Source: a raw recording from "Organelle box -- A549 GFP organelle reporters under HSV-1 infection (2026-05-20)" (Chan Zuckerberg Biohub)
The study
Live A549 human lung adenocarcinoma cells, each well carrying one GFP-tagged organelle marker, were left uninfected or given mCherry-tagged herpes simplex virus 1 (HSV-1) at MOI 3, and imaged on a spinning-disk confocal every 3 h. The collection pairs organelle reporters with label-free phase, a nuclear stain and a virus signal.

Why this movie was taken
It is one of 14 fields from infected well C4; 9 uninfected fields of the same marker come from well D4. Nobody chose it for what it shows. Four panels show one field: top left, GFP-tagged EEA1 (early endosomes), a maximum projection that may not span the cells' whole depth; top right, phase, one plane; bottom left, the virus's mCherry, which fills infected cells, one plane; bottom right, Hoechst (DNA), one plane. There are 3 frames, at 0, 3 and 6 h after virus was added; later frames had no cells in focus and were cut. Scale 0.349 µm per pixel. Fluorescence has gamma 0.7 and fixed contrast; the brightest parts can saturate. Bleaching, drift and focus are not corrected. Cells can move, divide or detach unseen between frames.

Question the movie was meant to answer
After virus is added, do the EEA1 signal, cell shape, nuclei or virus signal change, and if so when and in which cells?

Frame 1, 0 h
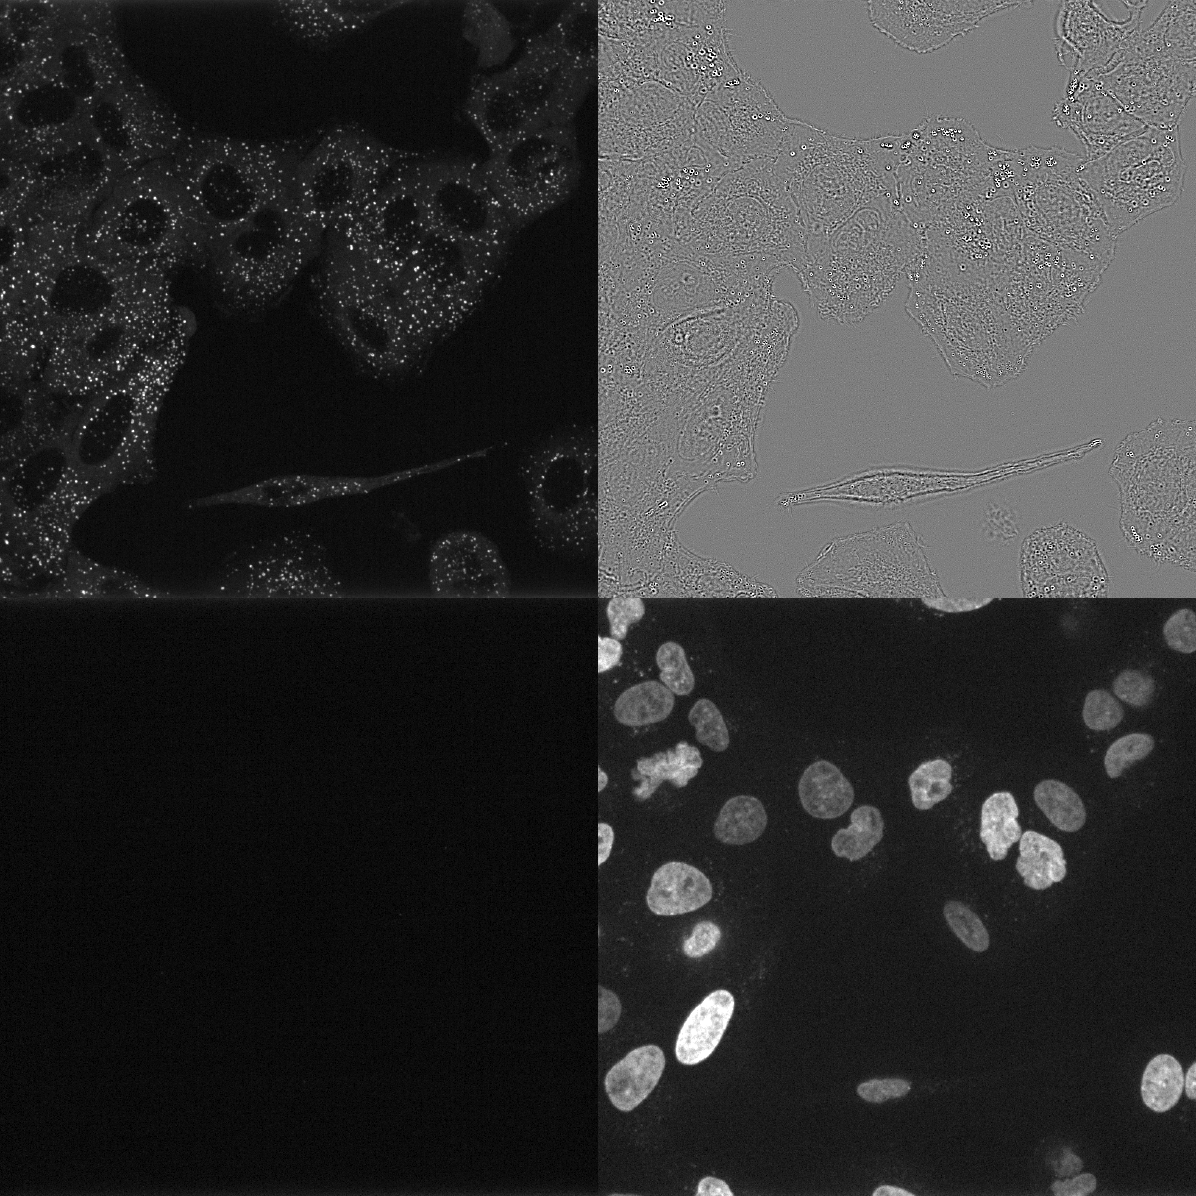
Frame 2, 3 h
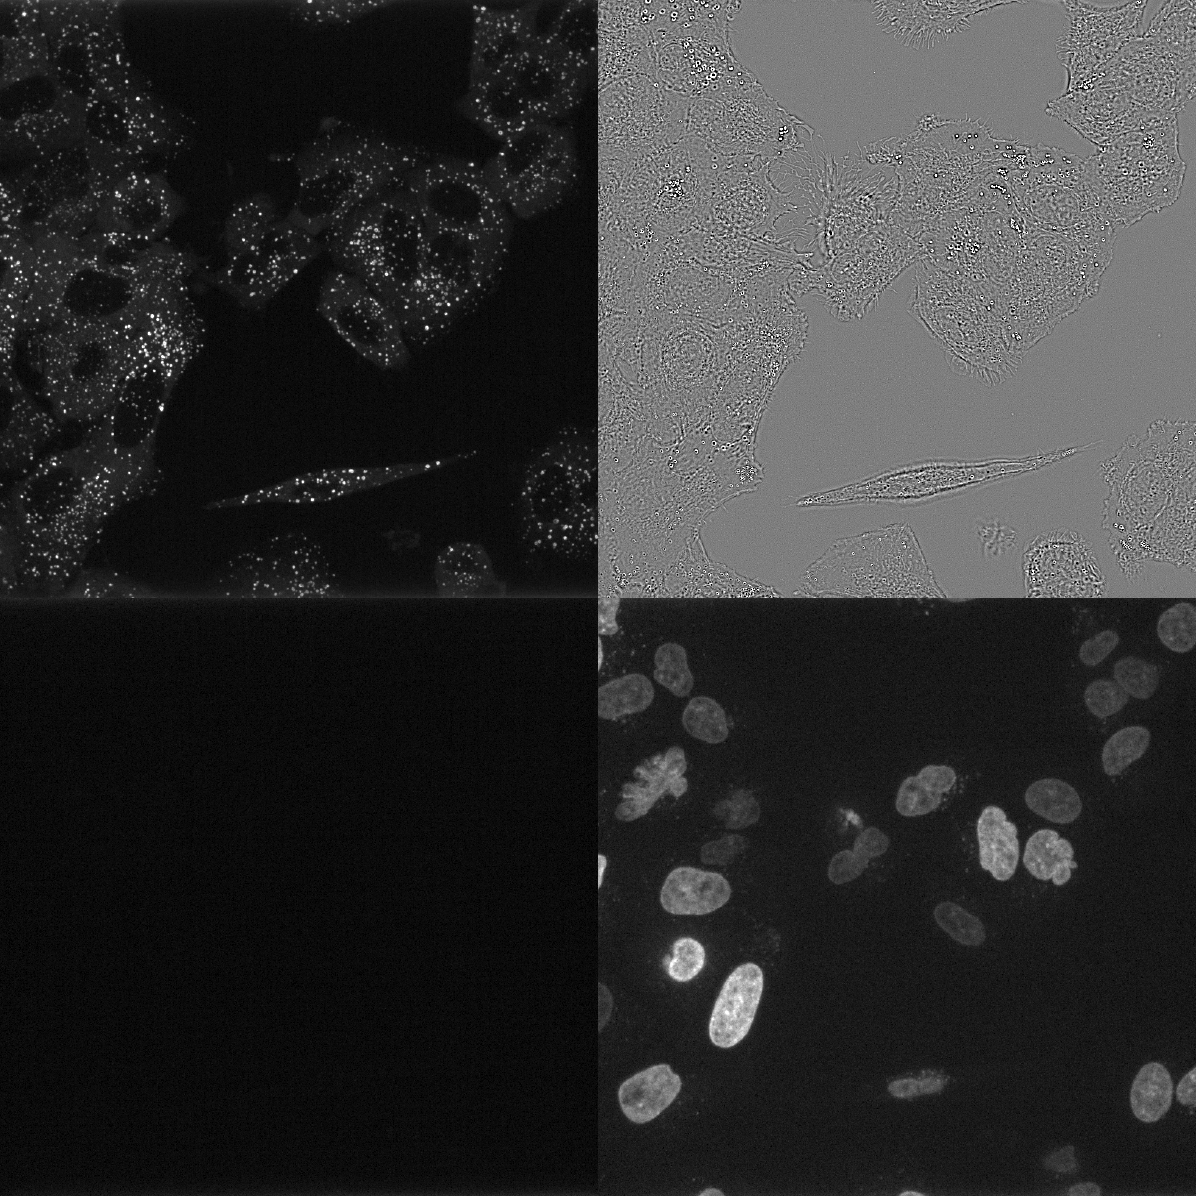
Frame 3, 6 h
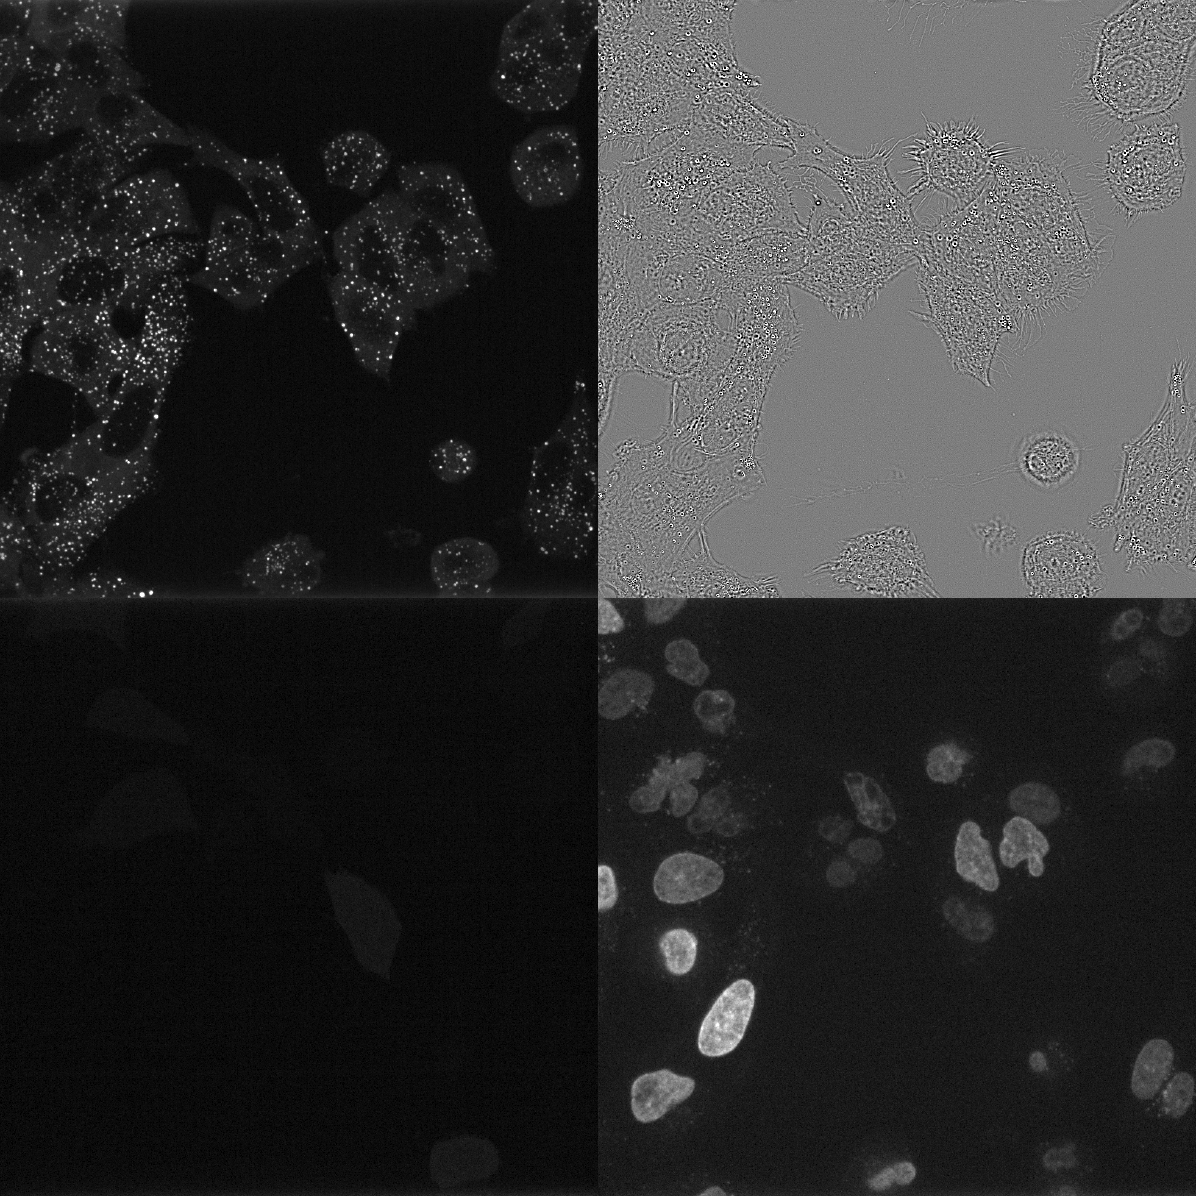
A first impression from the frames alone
Cells that express virus first already had dim Hoechst before any viral mCherry. In the frames, the clear mCherry cells at 6 h (pointed central cell, left-island cells) had dim nuclei at 0 h. The brightest nuclei, such as the elongated one low in the left island, stay mCherry-negative or nearly so. The notes record a strong inverse relation across 22 followed nuclei, not reproduced by the few nuclei matched in a neighbouring infected field. Hoechst intensity depends on DNA content, chromatin state and dye efflux, and A549 is known to contain dye-effluxing cells. A pre-existing cell state such as cycle phase or efflux might set how fast viral genes switch on. Alternatively, Hoechst might itself hinder viral transcription where it accumulates. Focal height could produce the same relation, because both signals are single-plane.

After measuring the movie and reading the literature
Dim DNA stain modestly foretells earlier herpes gene expression
In one infected well, 21 of the 34 nuclei with the faintest DNA stain at the start showed virus signal at 6 hours, against 9 of 34 of the brightest, but the trend was strong mainly in this movie, absent in one of four fields, and its cause is untested.

Two things cannot be established here: whether the relation holds for Hoechst summed through the nucleus, because only one slice was saved, and what causes it. All fields measured (4 of 14) come from one well, and matching was not blind.

Cells given the same herpes dose switch on viral genes at different times. In the selected movie the reader's observation is right: of 20 followed nuclei, 5 were clearly mCherry-positive at 6 h, and all 5 were among the 7 dimmest in Hoechst at 0 h (rho -0.79). Two of those 5 were out of focus at the start; without them rho is -0.73 with 3 positives. Dimness is not sufficient: 2 of the 7 dimmest were negative.

Over four fields, 21 of 34 dim-third nuclei were positive, 9 of 31 in the middle and 9 of 34 in the bright third. This is an excess among dim nuclei, not a graded law. Without the selected movie the counts are 16/27, 9/25 and 9/27 (p=0.03). Singly, C_4_1 agrees (p=0.024), C_4_6 agrees by rank but not by positive/negative test (p=0.14), and C_4_7 does not (p=0.43). Automatic links give the same pooled size (0.81x without the main field, p=0.035). One uninfected field produced rho -0.39 from red noise alone, so correlations are weaker evidence than counts above noise.

The virus did not make these nuclei dim: uninfected cells show a similar spread and tend to keep their Hoechst rank for 6 h (rho 0.87 and 0.53). Nor are bright cells shown to be resistant. In C_4_6, linked by position across two black frames, 0 h Hoechst was unrelated to mCherry at 15 h (rho 0.00, n=22), and 4 of 5 bright, initially negative nuclei had turned positive.

Could the imaging create this? A single slice can make a tilted or defocused nucleus look dim; sharpness controls and in-focus selection leave the pooled effect but cannot exclude slice geometry. The GFP projection is not used, and saturation is negligible.

Nearest published result: Drayman 2017 (PMC5676043), where cell-cycle position, density and motility at infection predict HSV-1 onset. Pietila 2023 (PMC10374626) found little cycle dependence. Dye inhibition is unlikely: Hoechst 33342 did not alter an HSV-1 reporter at 20-200 nM (PMC5571260). A549 has dye-excluding cells (PMC5113006), but dim control nuclei lost no extra dye.

Verdict: a modest association in one well, strongest in the movie chosen for it; a new readout of a known principle, mechanism untested.

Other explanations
None of these was tested directly.

1. Cell-cycle phase or density (about 30% as main driver). For: Drayman 2017, G1-S permissive, late G2/M less. Against: Hoechst range too wide; area inconsistent; neighbour count and position do not remove the pooled relation (-0.43); Pietila 2023 finds little cycle dependence. C_4_6 alone did show fewer positives with more neighbours (rho -0.44, p=0.02).

2. Dye uptake or efflux state (about 30%). For: ABCG2-dependent side population of about 18-20% in A549 (PMC5113006). Against: in uninfected D_4_4 dim and bright nuclei kept 0.72 and 0.73 of their Hoechst over 6 h, so no continuing extra loss from dim cells; uninformative if dye stayed in the medium.

3. Focus or slice geometry (about 15%). For: 2 of 5 main positives out of focus; sharpness itself correlated with mCherry in the main field (rho -0.42, p=0.04). Against: pooled relation survives area and sharpness (-0.44) and in-focus selection (0.74x, p=0.004, n=93).

4. Hoechst slows HSV-1 (about 7%). Against: 20-200 nM Hoechst 33342 did not change an HSV-1 reporter at MOI 5 (PMC5571260); ridinilazole 10 uM did not change HSV-1 yield (PMC12716813). The dose here is unknown.

5. Dilution of mCherry in large cells (about 5%): main medians differ about 6-fold and area is inconsistent, but cell volume was not measured.

6. Red autofluorescence or background: can bias ranks (one control rho -0.39) but stays below 0.0027, under the 0.006 cut.

7. Virus already dimming nuclei at 0 h (<5%): uninfected spread similar.

8. Chance or selection: the main field was singled out; without it the evidence is p about 0.03.

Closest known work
Nearest: PMC5676043 (Drayman 2017, mBio; passages opened) with commentary PMC5750403 (opened). Same: live single cells, state at infection predicts HSV-1 reporter onset; early-cycle cells favoured, with density and velocity. Differs: state from geminin/RFX7 and image features, not Hoechst level. What is left as new: a dim live Hoechst signal in A549 as the predictor, and its disappearance by 15 h in one field.

PMC10374626 (Pietila 2023; opened): fixed, multiplexed, includes A549. G1 cells slightly less infected; cycle, size and DNA-content-type features explain little; no preferred pre-existing state resolved early. Argues against a strong predictor of this type.

PMC5571260 (opened): Hoechst 33342 blocks vaccinia, not the HSV-1 reporter. PMC12716813 (opened): ridinilazole inhibits HCMV, not HSV-1/2.

PMC5113006 (opened) and PMC3756282 (opened): Hoechst-excluding side populations in A549 and A549/DDP; no virus.

PMC6814756, PMC6570482, PMC12153267: not opened, abstracts in search only; single-cell HSV-1 heterogeneity.

Searches for Hoechst-low or efflux state predicting HSV infection returned nothing on point.

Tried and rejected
Rank correlation over all nuclei as sole test: one uninfected field gave -0.39 from noise; replaced by a cut above noise with permutation within fields. A graded dose relation: rejected, middle and bright thirds are alike (9/31, 9/34). Bright cells as resistant: rejected in C_4_6, 4 of 5 turned positive by 15 h. Illumination position, area and sharpness as full explanations: pooled relation survived. EEA1-GFP around the nucleus as predictor: none (|rho| about 0.15). Faster dye loss from dim control cells: not seen. Weaker variants also found: in C_4_6, rho for slice-summed Hoechst is -0.32 (p=0.11) and in C_4_7 -0.20 (p=0.31); the three-field ratio varies from 0.80 to 0.69 with the mCherry cut. C_4_7's 3 h frame is very dim, so its matching is least secure and may hide a relation.

